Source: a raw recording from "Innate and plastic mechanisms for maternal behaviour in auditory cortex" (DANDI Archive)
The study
The authors image calcium in excitatory or inhibitory neurons of the auditory cortex of female mice while playing pure tones, pup distress calls, or calls morphed in tempo. They ask how much of the cortex's sensitivity to pup calls is innate, and how experience with pups and oxytocin shape it.

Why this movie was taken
It is one of many recordings in the collection, a baseline session in a pup-naive virgin female (C57BL/6) before co-housing with a mother and litter. The single grey panel shows auditory cortex in vivo, with a calcium indicator (type not stated) in excitatory neurons; a cell brightens as calcium rises with firing. Pup calls were played, but sound times are not stored; the session label lists call names including j21, which the file's notes class as non-prototypical. Frames are about 0.26 s apart; the clip covers 59.14 s (232 frames) from the middle of a 1,220-frame recording. Each frame is a running mean of 3 (0.8 s), lightly smoothed, at fixed contrast with gamma 0.7, enlarged 1.5-fold. Motion and bleaching are not corrected. Scale unknown; the view may be rotated or mirrored. The clip was not chosen for its content and may be uneventful.

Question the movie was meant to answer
Which excitatory neurons, if any, change in brightness during a session of pup-call playback in a pup-naive female, and when, how strongly and for how long?

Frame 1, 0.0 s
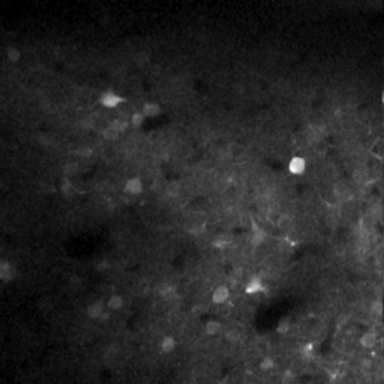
Excitatory neurons in the auditory cortex of a pup-naive female are being watched through a calcium indicator. When such a cell fires, voltage-gated channels admit calcium, the indicator binds it and the soma brightens, then fades over a fraction of a second to seconds as calcium is pumped out. Sound reaches these neurons through the auditory thalamus and local recurrent circuits, while inhibition keeps firing sparse. Pup distress calls are rhythmic trains of syllables, and the session asks which cells respond to them before maternal experience or co-housing could retune the circuit. Call times are not stored, so a brightening here cannot be tied to a particular call.

At this moment most labelled somata are dim and only slightly brighter than the surrounding neuropil, the mesh of dendrites and axons, which fits low resting calcium. Unlabelled dark patches are probably blood vessels, with the smaller ones perhaps unlabelled cell bodies. A few cells stand out: a round, evenly filled soma, an angular one with a tapering process, and an irregular one beside a large dark patch. One frame cannot separate firing from strong expression; the round cell's filled nucleus makes heavy expression or chronically high calcium plausible. Only changes over time will tell.

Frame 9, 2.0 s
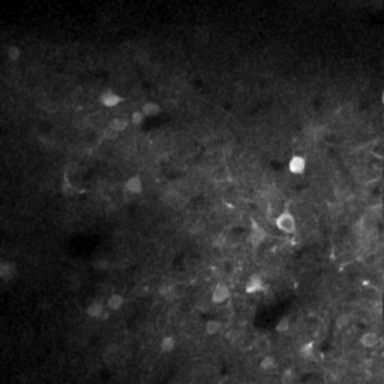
One excitatory neuron has begun to fire, almost certainly in a burst. Its soma barely stood out from the neuropil until about 1.3 s, then appeared by 1.8 s and was brighter still at 2.0 s. Its cytoplasm lights up as a ring around a darker nucleus, either because calcium entering across the membrane reaches the nucleus later or because the nucleus holds less indicator. The short processes leaving the soma brighten too, probably because back-propagating spikes open calcium channels in the dendrites.

Over the same interval, thin neurite segments and bright spots appear nearby, a cell across the field with a curved process brightens weakly, and the diffuse neuropil brightens by about a tenth. Such near-synchrony suggests shared input, either a call or spontaneous network activity; the three-frame averaging blurs the exact order. Most somata hold their position and brightness, so a focus shift is an unlikely cause. The round, filled cell holds a high, steady level, but two seconds is too short to tell heavy expression from sustained calcium loading after earlier firing.

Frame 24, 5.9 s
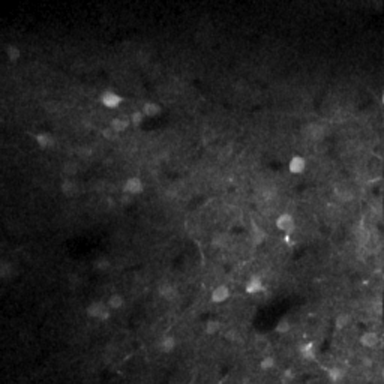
The neuron that burst is now clearing its calcium. Its soma peaked near 2.6–2.8 s, had dimmed by 3.3 s, then faded more slowly to a weak glow at 5.9 s, as pumps and exchangers remove calcium and the indicator releases it. Its ring gave way to a nearly even fill within about a second of the burst, so the nucleus probably contains some indicator and its calcium lags the cytoplasm.

Activity has moved to other cells. The cell with the curved process faded by about 3.3 s, while a neighbour with a thin process appeared from about 4.1 s and persists. A soma and its connecting neurite near the large dark patch lit up by 4.6 s and are now fading. This staggered order suggests sparse, shifting firing rather than one shared response.

Just beside the first soma, a spot appeared at 5.1 s and intensified while that soma dimmed, so it probably belongs to another cell's neurite, or to a local dendritic event. The round cell has lost about 40% of its signal since 2.0 s, with a brief rebound near 4 s. A fall that large fits calcium being cleared after earlier firing, interrupted by a little renewed entry, better than a fixed, heavily expressed label.

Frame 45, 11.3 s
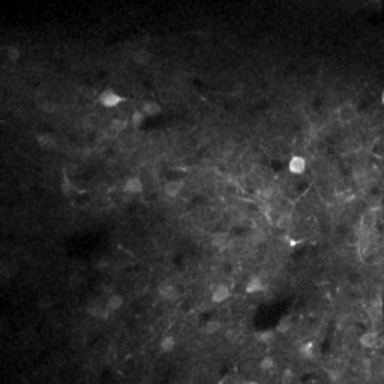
The round, filled neuron has now fired strongly. Its signal fell to under a third of its opening level by about 9 s, stayed low until 10.8 s, then rose sharply by 11.3 s while most somata held their position and brightness. This long fall and abrupt rise fit calcium being cleared after earlier firing, then re-entering with a new burst. Heavy expression may add to its baseline, but the cell is clearly responsive.

The neuron that burst first is almost back to baseline. The spot beside it nearly faded by about 9.5 s, while a slightly displaced spot with side branches, faintly present at the start, brightened by 10.2 s and strengthened. This is probably a dendritic segment of another cell.

Neurites near the large dark patch lit up around 7–8.7 s and faded. By 10.2–11.3 s a different set was bright in mid-field and around the round cell, a distant branched cell had appeared, and the diffuse neuropil had risen with them. With the tissue nearly still, both episodes probably report brief network drive, possibly sound-evoked, but call times are unknown.

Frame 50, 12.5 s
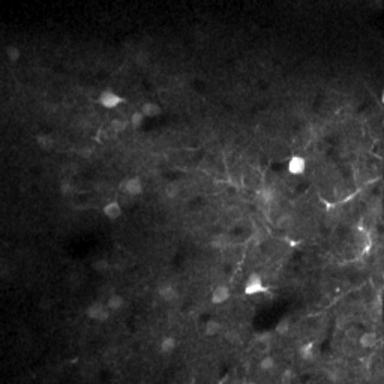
The round neuron and the irregular neuron beside the large dark patch are loading calcium together, probably through bursts of spikes. The round cell climbs to about 11.8 s and then stays at display maximum, so its true peak is hidden. The irregular cell lags slightly, climbing mostly from 11.5 to 12.3 s; its base and process outshine its upper part, but both parts rise in step, which favours one unevenly filled neuron over two overlapping cells. A third soma, across the field, emerges from about 11.8 s.

Mid-field, a plexus of thin and beaded branches radiates from a diffuse centre that brightens over the same second, probably the arbor of another neuron whose soma lies just out of focus. A branched neurite near the round cell and a curved segment beyond it also intensify, as back-propagating spikes or strong synaptic input could produce, and the diffuse neuropil is about a fifth brighter than at 10.2 s. Somata hold their positions, so a focus shift explains little of this. Several cells, an arbor and the neuropil rising together make shared drive likely, whether from a call or from spontaneous network activity.

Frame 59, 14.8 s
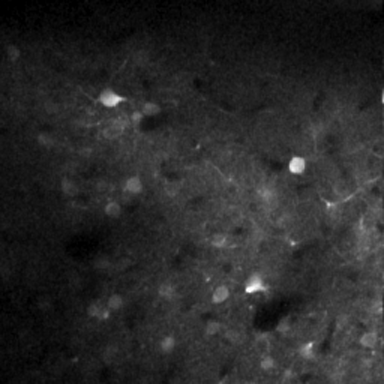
The round and irregular neurons are now probably clearing calcium after their bursts. The round soma drops below display maximum from about 13.8 s but stays very bright at 14.8 s, and the irregular cell loses brightness from its process and upper part while its base stays bright. Pumps and exchangers probably remove calcium slowly from somata this heavily loaded, though late spikes could also prolong the signal.

The neurites change faster. The long thin process and the beaded one fade by about 13.3 s, the curved segment loses half its signal within about a second of its peak, and the branched one beside the round cell dims more gradually. The diffuse mid-field centre and the neuropil around it decline with them. This ordered decay, with no sideways movement of the somata, fits calcium leaving thin processes first.

The angular neuron is starting to load. Its soma gains about a third in brightness from 14.1 to 14.8 s, and processes on both sides light with it, as an early burst would produce. A fine dark line near it, probably a small vessel, deepens slightly, so a small depth change may contribute to the thin processes.

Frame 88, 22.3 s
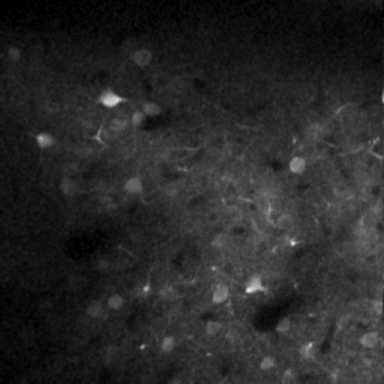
The angular neuron has fired a strong burst. Its soma climbs from about 14.8 s to a peak near 16.4 s, reaching about 1.7 times its 14.8 s level, and three processes light with it, as back-propagating spikes would produce. The tissue does not slide during this rise, so calcium entry is the likeliest cause. The soma then loses about a quarter of its signal by 22.3 s, while the round cell dims most by about 17.4 s and then more slowly.

The soma that had glowed faintly from 4 to 5 s re-emerges by 18.4 s and brightens by 19.7 s with two lit processes, probably through a burst whose spikes invade its dendrites; it remains bright at 22.3 s. A small spot with a rising process peaks near 18.4 s and decays, perhaps a dendritic event or part of an out-of-plane cell.

Neurites that cluster beyond the large dark patch at 17.4–18.4 s coincide with a brief tissue shift, so focus may contribute to them. Those that scatter across mid-field at 22.3 s appear in still tissue as the neuropil brightens, so brief network drive, perhaps a call, is likelier. Among them, a small Y-shaped neurite beside the angular neuron flashes, as it did near 12.8 s: probably a branch with repeated calcium entry.

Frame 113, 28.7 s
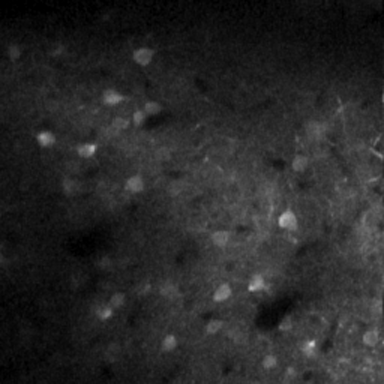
An excitatory neuron near the round cell has fired a strong burst, probably the same cell that fired near 2 s. Its soma was barely a faint ring at 22.3 s; by 23.3 s calcium filled its cytoplasm around a darker nucleus and lit a thick forking process, likely its main dendrite invaded by back-propagating spikes. The forks fade by 25.6 s as thin branches clear quickly, while the soma, its nucleus now filled, dims slowly through 28.7 s. The spot beside it was bright before the burst, supporting a separate process.

Scattered neurites and spots brighten with this burst, suggesting shared input, possibly a call. Meanwhile the round, irregular and angular neurons keep losing calcium.

A soma low in the field with a bright edge brightens by 27.6 s, probably firing. Another appears abruptly at 28.7 s, but somata then shift slightly, thin processes vanish and a ring-like cell looks filled, so a focus change may have revealed it.

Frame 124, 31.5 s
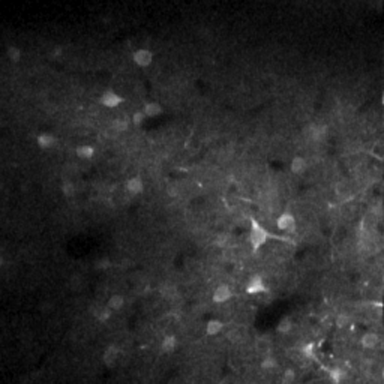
A multipolar excitatory neuron has just fired a burst, probably of several spikes. At 31.0 s only faint traces of its processes show beside the brightest soma of 28.7 s; by 31.5 s calcium fills its cell body and three tapering processes. Such simultaneous filling fits spikes spreading back into the proximal dendrites. One dendrite passes beneath the neighbouring soma and ends where a small spot sat at 28.7 s, so that spot may be part of this neuron's dendrite rather than the neighbour's.

The irregular neuron beside the large dark patch brightens again at 31.5 s, most at its base, and a smaller soma on the same side of that patch starts to rise with it, suggesting new bursts and perhaps shared drive. An earlier phase, from about 29.2 s, lit a cluster of puncta and a thick process beyond the patch, most strongly near 30.2–30.7 s; the tissue was shifting then, so focus change may contribute to it. The multipolar cell's rise, among stable neighbours, came after that shift had settled. The soma that appeared at 28.7 s is still bright after the shift, so it probably did fire. The soma with the bright edge has faded, consistent with calcium clearance.

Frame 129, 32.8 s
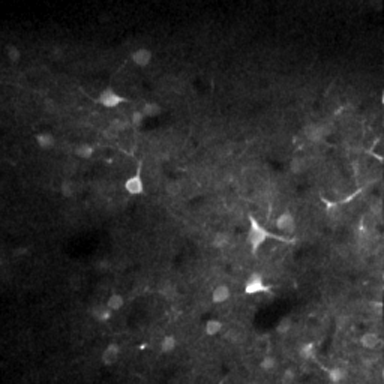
Another excitatory neuron, across the field from the multipolar cell, has joined the activity with a probable burst. Its soma is an evenly dim disc until about 31.7 s, then calcium climbs through 32.8 s in a ring of cytoplasm around a darker nucleus. A process leaving it lights from 32.0 s and its fork by 32.3 s, as expected if back-propagating spikes invade a dendrite.

The irregular neuron's base keeps loading and reaches display maximum by about 32.0–32.3 s, and its dimmer upper part rises in step, again as one unevenly filled cell would. The multipolar neuron and a small soma beside the large dark patch peak near 32.0 s and then dim. The angular neuron gains nearly half its brightness from 32.0 to 32.8 s and relights its processes, and the soma with the bright edge, low in the field, begins a second rise from 32.5 s. A branched neurite beyond the multipolar cell also brightens strongly.

At least six neurons thus load within about two seconds, while the neuropil brightens and then falls back and the somata barely move. Shared drive is the likeliest explanation, though the onsets are staggered; focus change is not needed.

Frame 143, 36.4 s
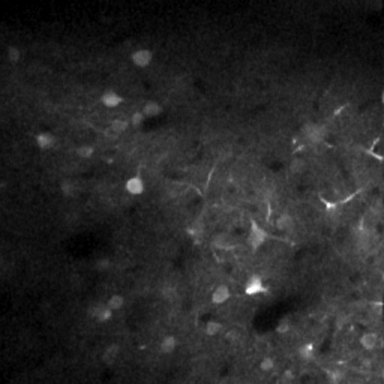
The last burst has ended in two neurons, and their calcium is now redistributing and being cleared. The multipolar cell dims steadily from about 33.3 to 36.4 s, its dendrites along with its soma. The cell that showed a ring at 32.8 s peaks near 33.5 s, loses its forked process by about 34.6 s, and its soma becomes evenly filled by 35.8–36.4 s, again suggesting that nuclear calcium lags the cytoplasm while thin dendrites clear first. The irregular neuron's base has eased by about 15% from its clipped peak, so it is clearing, though slowly.

Firing continues elsewhere. The bright-edged soma completes its second rise by about 33.3 s and then decays, and the soma with two processes far across the field brightens again at 34.5–35 s. The curved neurite beyond the multipolar cell, rising since about 31.7 s, peaks near 34–35 s and starts to dim slowly, suggesting prolonged or repeated calcium entry.

A new set of neurites brightens mid-field, faint at 35.8 s and clear at 36.4 s. Two branches meet and continue toward a bright spot, probably one neuron's dendrite, its soma out of plane, invaded by spikes or driven by local input. Nearby somata barely shift, favouring activity, though thin processes could still enter focus.

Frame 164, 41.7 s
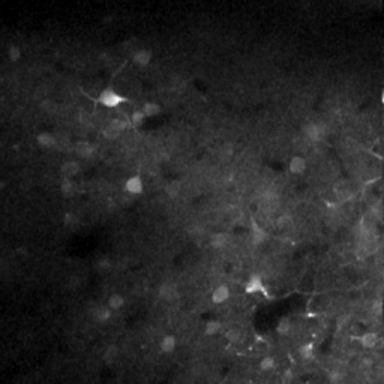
The angular neuron, across the field from the large dark patch, is starting another strong burst. Its tapered soma gains calcium by 41.0 s and is much brighter at 41.7 s, when several thin processes have lit around it, the same ones that lit with its burst near 16 s. Neighbouring somata stay steady, so back-propagating spikes invading its dendrites explain this better than a focus change.

The irregular neuron behaves differently. By 38.1 s a process appears to leave its base, skirt the dark patch and fork into a beaded branch and a long smooth one; both are clear at 38.9–39.9 s, then fade. Its soma does not brighten and its base loses about a quarter, so a somatic burst is unlikely. Puncta light around the patch at the same time, while surrounding somata hold their position. Local dendritic calcium entry is therefore plausible, but the patch's edge also sharpens, so local tissue movement at this probable vessel may have brought the arbor into view.

The mid-field branched neurite vanished by about 38.1 s, and the curved one dimmed. The round cell, undetectable at 36.4 s, returns as a faint disc from about 37 s and gains a little calcium near 40 s, probably from a few spikes.

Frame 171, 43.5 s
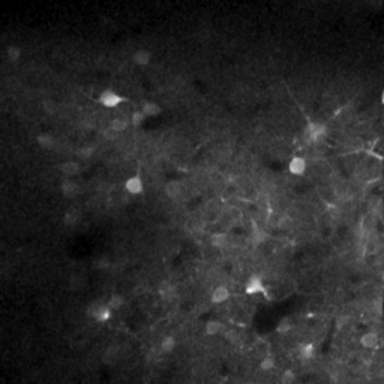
A group of excitatory neurons on one side of the field has probably begun firing together. The round neuron, the cell that burst near 11 s, stays dim until 42.5 s, brightens steeply by 43.0 s and is near a new peak by 43.5 s. Its outline and position barely change, so calcium entry from a spike burst explains this better than focus. A nearby multipolar neuron follows at 43.3–43.5 s, its soma and radiating dendrites brightening together, as back-propagating spikes would produce. The irregular neuron, whose calcium had been falling, begins to rise again at 43.5 s.

A forked neurite and mid-field segments also brighten from about 43.0 s, making shared drive plausible, perhaps a call. The round and irregular neurons also loaded together near 12 s, so they may share input. The arbor skirting the large dark patch has largely faded by this step.

Low in the field, a soma's bright edge starts intensifying earlier, from about 42.2 s; this is the bright-edged cell active near 27.6 and 33 s. Meanwhile the angular neuron loses its dendritic signal before its soma, consistent with faster clearance in thin branches.

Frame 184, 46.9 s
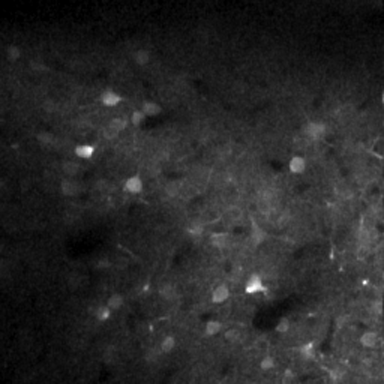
Excitatory activity has passed to a cell near the angular neuron, which has probably fired a strong burst. Its soma is a faint disc at 43.5 s, brightens slightly by 44.5 s, then climbs steeply through 45.1 s to a peak around 45.8–46.3 s. It is the cell that appeared at 28.7 s, and this second rise in still tissue shows that it fires. One side stays brighter, perhaps because calcium or indicator is uneven.

Others join over the same seconds. The irregular neuron reloads to a new plateau by about 44.3 s, a small soma beside the large dark patch brightens briefly to 45.1 s, and the bright-edged cell has a second, smaller rise to about 46.1 s. Mid-field, several branches converging on the faint centre that lit near 36.4 s light up at 44.0 s, are strongest around 44.5–45.1 s and have largely faded by 46.9 s, a brief spike-driven dendritic signal in a cell partly out of plane. Onsets spread over one to three seconds suggest spreading or loosely coupled firing more than one synchronous response.

The earlier group is now clearing: the multipolar cell loses its dendrites before its soma, and the round cell dims gradually. New puncta beyond the large dark patch appear without measurable sideways movement, so local activity is likelier than refocusing.

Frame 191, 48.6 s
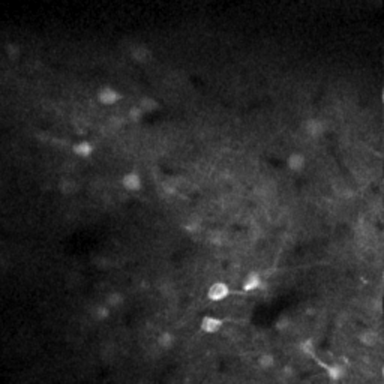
Two neighbouring excitatory neurons beside the large dark patch have probably begun bursting nearly together. Both somata are modestly bright until 47.6 s, start to rise by 48.1 s and climb steeply through 48.6 s, each with a thin process brightening in step, as back-propagating spikes would produce. The oval cell turns from an even fill to a bright ring around a darker nucleus, further support for cytoplasmic calcium leading nuclear calcium. Such close onsets suggest shared input, perhaps a call, though averaging hides the exact order.

Somata shift slightly and blur after 47.6 s, and puncta vanish, so the focal plane probably moved. That does not explain the pair's continued rise while most other somata fade or stay steady. It may explain the process appearing at the tapered neuron's bright neighbour, and the branches emerging beside the dimming irregular neuron.

Beyond the patch, a soma and the thick process linking it to another cell brighten from about 47.1 s, before the shift, making real calcium entry likely there.

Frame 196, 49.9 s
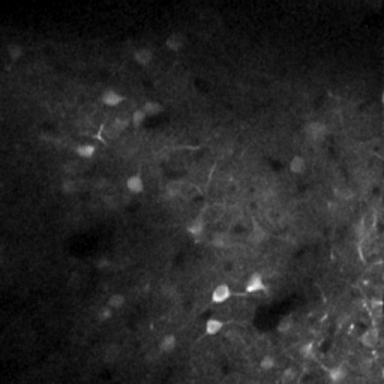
The paired neurons beside the large dark patch have passed the peak of their bursts and are starting to clear calcium. Both somata peak near 48.9–49.2 s; by 49.9 s the oval cell has lost about 30% of its signal and its neighbour somewhat less, though both stay well above rest. The oval cell's ring persists, its centre still about a fifth dimmer than its rim, so its nuclear signal has not caught up. A long thin process running from it away from the patch is clearest near 49.2 s and then fades, consistent with faster clearance in thin branches.

The tissue is drifting back after its shift, so some thin structures are hard to interpret. Puncta and beaded neurites beyond the patch return from 49.4 s, while the irregular neuron's branches vanish, the thick linking process thins and somata shift, so refocusing probably contributes there. The small Y-shaped neurite beside a steady soma brightens from 49.2 to 49.7 s. It flashed at the same place near 12.8 and 22.3 s in still tissue, so a new dendritic calcium event is likely. The mid-field centre where branches converged near 44.5 s also brightens, with a process rising from it.

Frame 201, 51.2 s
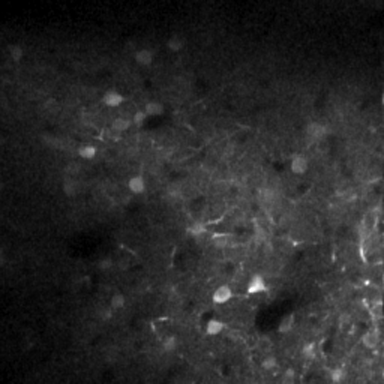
The two paired neurons beside the large dark patch keep clearing calcium. The oval cell falls by a further quarter between 49.9 and 51.2 s, and the thin process from it toward the irregular neuron weakens too. A rim still outlines its grayer interior at 51.2 s, so equilibration with its nucleus is slow or incomplete. The irregular neuron's base falls to about 50.9 s and then turns upward at 51.2 s, so it was clearing and is probably starting to fire again.

Many neurites change together at about 50.7 s: two processes beside the angular neuron, a bent one low in the field and several mid-field segments appear, while earlier mid-field segments vanish. Somata shift slightly and few of them brighten, so tissue movement probably exchanged some processes for others. Activity contributes as well. The branched spot near the first bursting cell, which lit near 11 and 20–24 s, begins a new rise at 50.7 s, and the Y-shaped neurite peaks near 50.2 s and loses half its signal within about a second, as it did after its earlier flashes. That repeated, similar decay favours calcium over focus for the Y-shaped branch.

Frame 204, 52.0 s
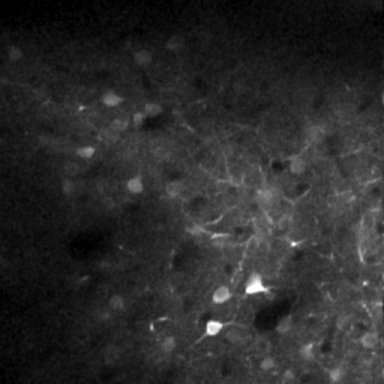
Two excitatory neurons near the large dark patch have probably fired again. The oval cell's close neighbour, its partner in the 48 s burst, had been fading. It then gains calcium from 51.7 s and is near display maximum at 52.0 s, with a process lit on either side, as back-propagating spikes would produce. The irregular neuron's base rises slightly earlier, from about 51.2 s, and its upper part brightens too, so it is spiking anew. The oval cell shows no rise, so the earlier pairing was not maintained and shared drive, if present, did not recruit it this time.

A beaded process runs from beside the oval cell into mid-field, faint at 51.5 s and clear by 52.0 s. It roughly aligns with the bursting neighbour's lit process, but it is visible before that soma clearly rises, and it also lit near 12 s while the neighbour was silent. It therefore more likely belongs to the mid-field arbor, whose branches re-emerge with it around the same diffuse centre, probably an out-of-focus soma. The branched spot near the first bursting cell keeps brightening and the neuropil rises. Somata also shift slightly, so focus may contribute to the thinnest processes, but the same ensemble lighting twice favours renewed activity.

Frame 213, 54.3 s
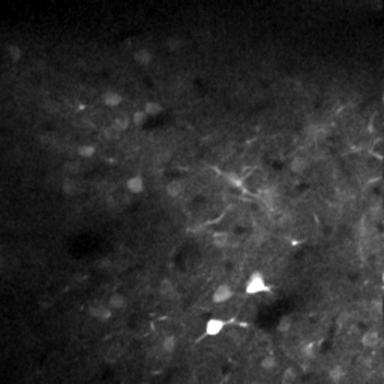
The oval cell's neighbour keeps a high calcium load after its burst, with its dendrites lit. The soma is at display maximum from about 52.2 s, hiding any later spikes. From then until about 53.5 s, a process leaving it curves past the oval cell and meets the beaded process into mid-field. It is probably this cell's dendrite invaded by back-propagating spikes, but the beaded part, which lit without this cell near 12 s, may belong to a crossing neuron. By 54.3 s that path is nearly lost, while a shorter branch toward the large dark patch brightens from about 53.5 s. Because these branches change in opposite directions while the tissue shifts, focus probably contributes alongside calcium clearance.

The irregular neuron also stays saturated, its upper part now bright too, while the oval cell fades to an even fill. The branched spot near the first bursting cell holds its brightness.

In mid-field, a small centre with radiating branches emerges at 53.3–53.5 s and strengthens several-fold by 54.3 s. It lies where branches lit weakly near 11.5 s, and the somata beside it do not rise with it, so a neuron starting to fire is likely, although the moving tissue may have brought it closer to focus.

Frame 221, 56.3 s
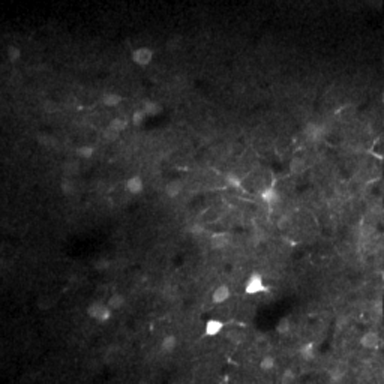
A peripheral excitatory neuron has probably just begun a burst. Its soma is a faint disc until about 55.6 s, then calcium outlines a ring of cytoplasm around a darker nucleus by 56.1–56.3 s. Nearby somata do not brighten with it, so spike-driven calcium entry explains this better than focus. The bright-edged cell low in the field brightens earlier, by about 55.0–55.3 s, another of its repeated responses; the offset argues against one tightly synchronous event.

In mid-field, the diffuse patch resolves into a compact soma. Processes above and below it are clear by 55.3–55.6 s, and its centre is still gaining brightness at 56.3 s. The tissue has settled by then, so this is probably a burst in the neuron whose arbor lit near 12 and 52 s, with a small depth change possibly sharpening it. Its branched neighbour peaks near 55.0 s and then loses its processes, as a cell clearing a slightly earlier burst would.

The irregular neuron and the oval cell's neighbour stay near display maximum. The latter's branches fade first, consistent with faster clearance in thin dendrites.

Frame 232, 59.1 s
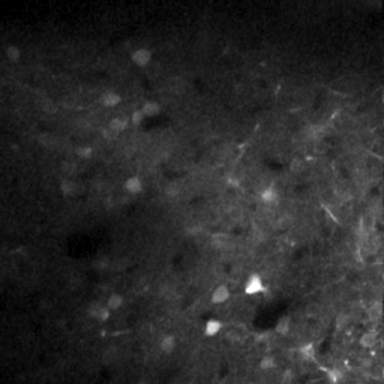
Most of the active excitatory neurons are now clearing calcium. The oval cell's neighbour falls below display maximum from about 57.9 s and keeps dimming to 59.1 s, while its short branch is almost lost. The peripheral neuron turns from a ring to an even fill by about 57.9 s and then begins to dim, again suggesting that nuclear calcium lags the cytoplasm. The compact mid-field soma peaks near 57.3 s and decays after its processes have begun to fade, and its branched neighbour dims throughout, as calcium clearance after bursts would produce. The irregular neuron declines only slightly from its bright plateau, through slow clearance or continued spiking.

From about 58.6 s, a straight neurite, puncta and the thick process linking two cells beyond the large dark patch appear together, and at least one of the linked somata brightens. The other somata barely move, so this is probably a new episode of local activity, though a small depth change cannot be excluded.

Over the clip, firing is sparse and staggered, with repeated bursts in several cells, yet onsets gather into brief episodes more than independent cells would produce. Without call times, none can be called a pup-call response.

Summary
Excitatory neurons in auditory cortex admit calcium when they spike, then clear it with pumps and exchangers. Sparse firing therefore appears as somata that brighten within about a second and fade over seconds. Several cells fired repeatedly: one at about 2 and 23 s; the round cell at 11 s and again at 43 s; the angular (tapered) cell at 15–16, 32.5 and 41 s; the irregular cell at 11.5, 31.5, 43.5 and 51 s; the oval cell's neighbour at 32, 45, 48 and 52 s. The bright-edged cell rose at least five times. Onsets gather into loose episodes near 2, 8, 11, 22, 32, 38 and 44 s, while the tissue barely moved, and the diffuse neuropil brightens in most of them. More follow at 50–55 s, amid some movement. Dendrites often lit with their soma and faded first, as expected of back-propagating spikes and fast clearance in thin branches. Tissue shifts were confined mainly to about 18, 28–30 and 48–54 s; thin processes that appear only then remain ambiguous.

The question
The movie answers this partly. It shows which neurons changed and when, but not whether pup calls caused it. At least fifteen somata brightened. Their decay to half took from about 1–2 s (oval cell) to 4–5 s (the cell that burst at 23 s, the ring-shaped cell), and roughly 6–7 s for the irregular cell after its clipped 32.8 s peak. The round cell, bright at the start, was nearly gone by 36 s, fired again at 43 s and was faint at 59 s, so heavy expression alone cannot explain its early brightness. Strength can be ranked only roughly, because fixed contrast clips the brightest peaks and gamma compresses differences. The onset clustering exceeds what independent cells would give, but similar clustering appears in two other sessions from this mouse, with prototypical and with tempo-morphed calls. Mouse auditory cortex also has correlated spontaneous activity (PMC6968873), so spontaneous and call-evoked episodes cannot be separated without sound times.

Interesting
1. The same ensemble can light more than once. The mid-field arbor, with its beaded process and branched spot, and the irregular neuron were active together near 12 s and again near 52 s, while the round cell joined only the first time. This could mean a repeatedly recruited local group, by a call or by an internal event. I am moderately confident that the ensemble recurs, less so about why, since the tissue was moving slightly at 52 s. Repeated, time-stamped calls interleaved with silence would test it.

2. Several somata turn from a cytoplasmic ring to an even fill, within about a second in the cell that fired at 2 and 23 s but over several seconds in the oval and ring-shaped cells, suggesting that nuclear calcium lags. In other neurons nuclear calcium regulates CREB-dependent transcription (PMC10368568), so bursts here might engage it. I am moderately confident, since small focus changes could mimic filling in the slower cells. Separate nuclear and cytoplasmic indicators would test it.

3. The irregular neuron clears far more slowly than the oval cell, and it reloads before it has emptied, which keeps it bright for tens of seconds. This could reflect sustained spiking, strong calcium buffering by indicator, or poor health; in cultured cortical neurons, nuclear accumulation of GCaMP goes with disturbed calcium handling (PMC5904127), although the indicator here is not stated. Cell-attached recording during unsaturated imaging would separate these.

